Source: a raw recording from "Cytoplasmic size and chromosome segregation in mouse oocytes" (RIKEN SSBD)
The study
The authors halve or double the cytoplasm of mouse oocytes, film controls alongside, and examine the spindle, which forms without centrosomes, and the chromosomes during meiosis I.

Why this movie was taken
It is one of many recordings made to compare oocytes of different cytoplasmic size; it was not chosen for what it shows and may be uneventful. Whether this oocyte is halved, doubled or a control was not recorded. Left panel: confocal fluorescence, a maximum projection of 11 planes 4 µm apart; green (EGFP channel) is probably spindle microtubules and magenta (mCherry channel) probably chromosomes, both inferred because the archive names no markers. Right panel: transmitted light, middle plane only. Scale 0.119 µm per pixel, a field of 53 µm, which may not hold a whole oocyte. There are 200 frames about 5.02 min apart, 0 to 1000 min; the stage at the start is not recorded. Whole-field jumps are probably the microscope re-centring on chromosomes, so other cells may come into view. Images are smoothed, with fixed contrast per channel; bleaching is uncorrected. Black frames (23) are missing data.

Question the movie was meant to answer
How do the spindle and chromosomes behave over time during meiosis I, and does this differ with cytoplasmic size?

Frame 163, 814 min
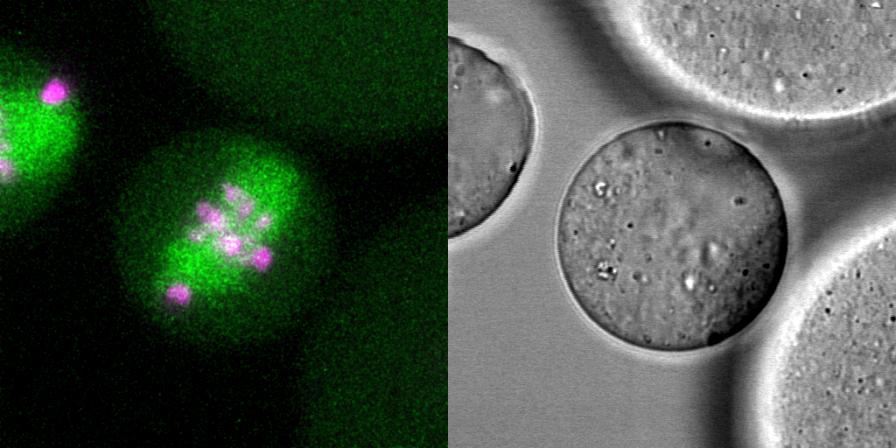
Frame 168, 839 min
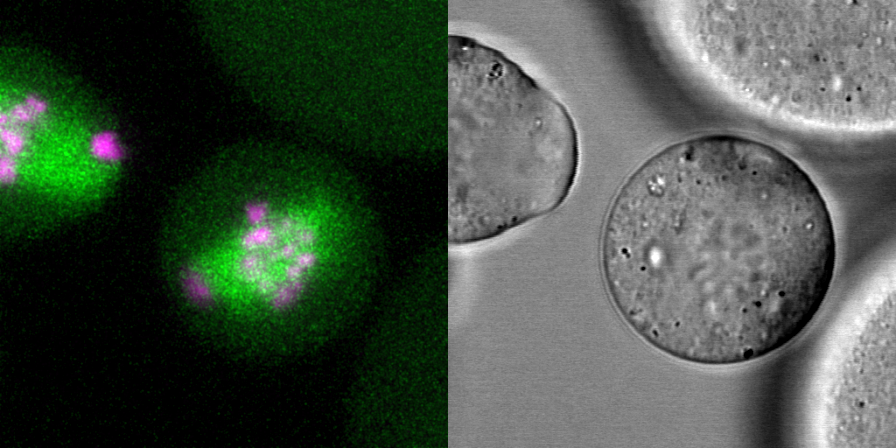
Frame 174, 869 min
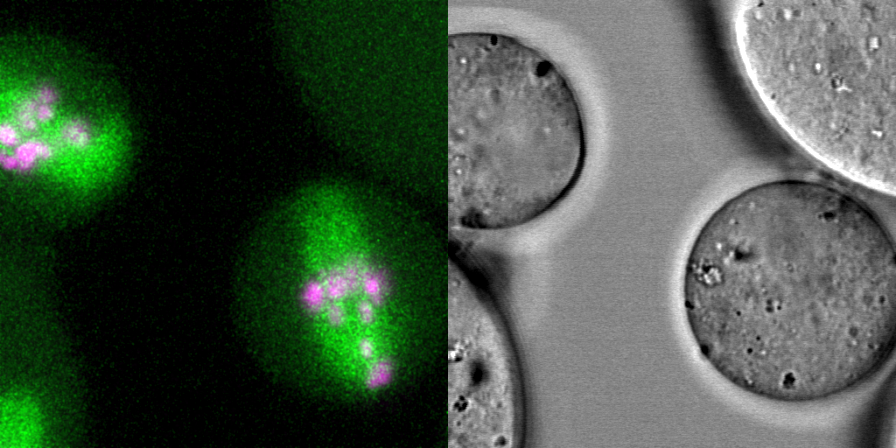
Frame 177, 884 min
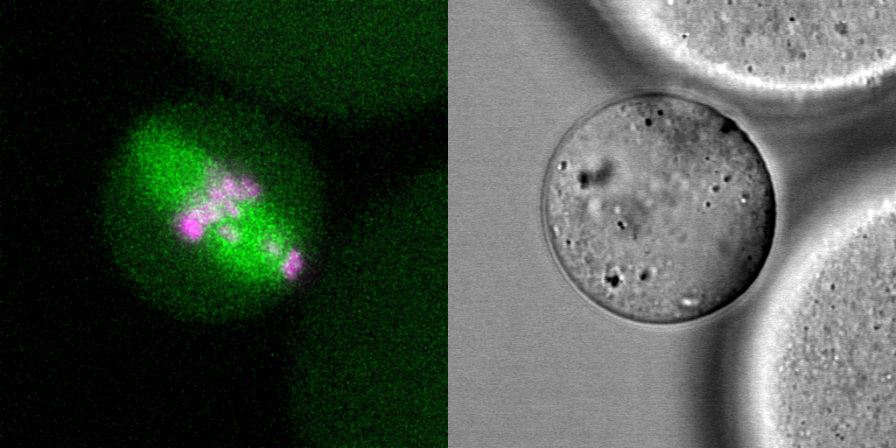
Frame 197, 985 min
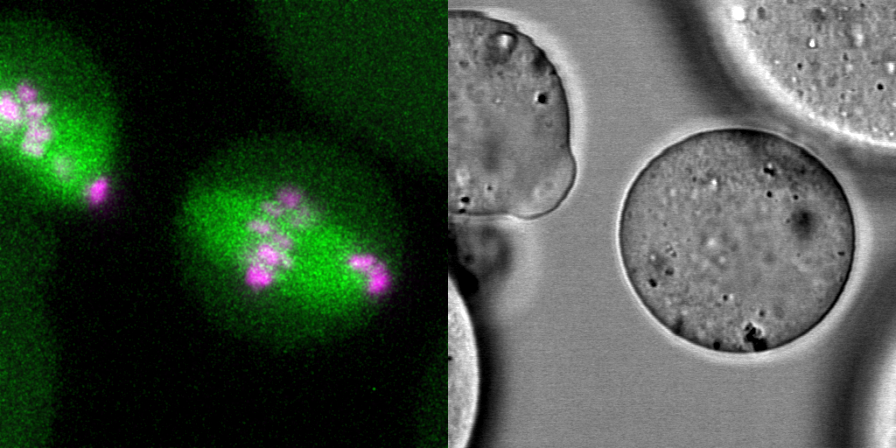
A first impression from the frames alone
The cortical bulge comes and goes with the position of one stranded chromosome. Seen: the cell tapers and bulges at 824-849 min, when a bright chromosome lies at the cortex beyond the spindle pole. It is round at 869 min, when no bright chromosome lies there and a paler body sits several micrometres inside the spindle half. It bulges again at 985 min, when a bright chromosome is back at the cortex, and the lobe then looks clear in transmitted light. Known: chromatin near the cortex of mouse eggs can induce an actin cap and local protrusion. Inference: a single chromosome may be enough to switch cortical activity on and off reversibly in a polar body. A spindle pole pushing outward, or rolling that hides the bulge, is also possible. The cell was out of view for much of the interval, so there are only two episodes.

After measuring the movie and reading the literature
One small cell bulges near a stray chromosome
In one small cell, probably a polar body, a bulge is seen twice when chromatin lies near the cell edge and is gone in two measured frames when it appears deeper, but a second small cell with chromatin just as near its edge never forms such a bulge, so the cause is open.

In mouse eggs, chromosomes near the surface polarise the cortex above them, and during division that cortex can protrude. The first reader asked whether one stray chromosome does this, on and off, in a small cell that is probably a polar body.

The tests that would decide this could not be run: depth, actin or myosin, and microtubule removal. The one available comparison went against a simple version. A neighbouring small cell has bright chromatin 1.4-2.8 µm from its edge in 17 of 31 frames, and in all 17 its outline there is broad, with a radius of 10.4-13.1 µm. It does sit slightly outward near that chromatin, by about half a micrometre in later frames.

The bulges themselves are real. The cell carries a broad clear lobe at frame 168, is round at 174-175, and is lobed again from 194, with a neck at 197 and 200. Whenever the outermost chromosome lies within 3.8 µm of the edge in projection, the nearby radius is 4.8-7.4 µm (12 of 12 frames, 8 of 8 with sound traces). At 7.4-7.7 µm it is 10-12 µm, but in two frames only, and at 5.9 µm it is still tight. In frames 168-172 the sharpest outline point is several micrometres from the chromosome's nearest edge. So this is one cell, two episodes and one observed collapse.

Projection and excerpting could produce part of the result. The fluorescence is a maximum projection of planes 4 µm apart, transmitted light shows one plane, and the cell is cut by the image border and missing for most of frames 177-193. A lobe turning up or down would look like a collapse with an inward-moving chromosome, and the red peak dims at that time. By eye a rim granule keeps its place, but a tracker could not secure that.

A pushing spindle pole is the main rival. Bright green lies closer to the edge in the bulging cell than in its neighbour, but within the bulging cell that gap does not follow the shape.

None of three other movies repeats it. L35 keeps an oval small cell, L18 smooths after division, L15 has none.

The nearest known result is in meiosis II, where the protrusion over an internalised chromatid set collapses with distance (PMC8448345). What is left as new is the setting: few chromosomes, a probable polar body and a second bulge. The source paper's full text was not available.

I hold chromatin-induced protrusion at about 40%, and the novel single-chromosome switch at 14%.

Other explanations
1. Spindle pole pushing or shaping the edge, about 27%. For: green fills the lobe region in both episodes; bright green lies nearer the edge in the bulging cell (1.2-2.1 µm) than in the close frames of the first cell (median 2.7 µm), though at one fixed threshold in cells of possibly different brightness. Against: within the bulging cell that gap does not track the radius (rank correlation -0.02 over 17 frames, 0.20 without poor traces).

2. The lobe persists but turns out of the imaged outline, about 18%. For: the red peak falls from 255 to 154 over frames 170-174, as tilt in depth, or a different body, would give; a cortical chromosome facing up or down looks deep in projection. Against: by eye a dark rim granule stays at the upper right through 168-175. An automatic tracker did not secure this: it gave -68, -51, -61, -36 and -56 degrees at 170, 171, 172, 174, 175 about hand-set centres, and appears to have picked another spot at 173. Rolling is not excluded.

3. Spontaneous blebbing or degenerating polar body, about 12%. For: two episodes only, non-bulging neighbour, shape change after division in L18. Against: same side as the chromosome both times.

4. Focus, image border or contact, about 3%: the lobe is sharp in several focal settings and faces empty medium.

Identity: small cells arise from filmed anaphase I in L35 and L18, so a first polar body is likely; this cell's birth was not filmed.

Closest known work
Nearest: PMC8448345 (opened, passages). In meiosis II of mouse eggs, protrusions form over two chromatid sets and the one over the internalised set collapses as its distance from the cortex grows; polarisation is described as dose- and distance-dependent. Same: protrusion and its collapse follow chromatin distance. Different: many chromatids, whole egg, anaphase II, actomyosin imaged. Left as possibly new: one or a few stray chromosomes, a probable polar body, a spindle with no anaphase seen, and a second bulge.

PMC3179692 (opened, passages): DNA beads induce caps; on activation the cap protrudes, also in nocodazole. Different: beads in eggs.
PMC2746308 (opened, passages): sperm chromatin raises a cortical cone that regresses by pronuclear formation. Different: sperm, activated egg.
PMC3690527 (opened, passages): Ran-dependent Cdc42 caps over chromosome clusters; active Cdc42 stays in the first polar body cortex until after cytokinesis. Different: no stray chromosome in a polar body.
PMC6168559 (opened, passages; abstract): spindle migration makes the membrane protrude after Cdk1 inactivation, which favours the spindle rival.

Searches by title and abstract of open papers found no stray-chromosome bulge in a first polar body.

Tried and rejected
Green-channel curvature and circle-fit bulge height in the bulging cell were dominated by noise, image-edge corners or merged neighbours. They did not show the effect: in a check the radius near the chromosome gave a rank correlation with distance of -0.10 on 5 usable frames (tightest radius anywhere: 0.56 on 14), and a check stopped on an error. They also missed lobes plain to the eye, so they count neither way. The L35 outline measure worked in 2 frames only. The granule tracker was unreliable. The idea that the small cells are leftover micromanipulation fragments was set aside as less likely after L35 and L18.

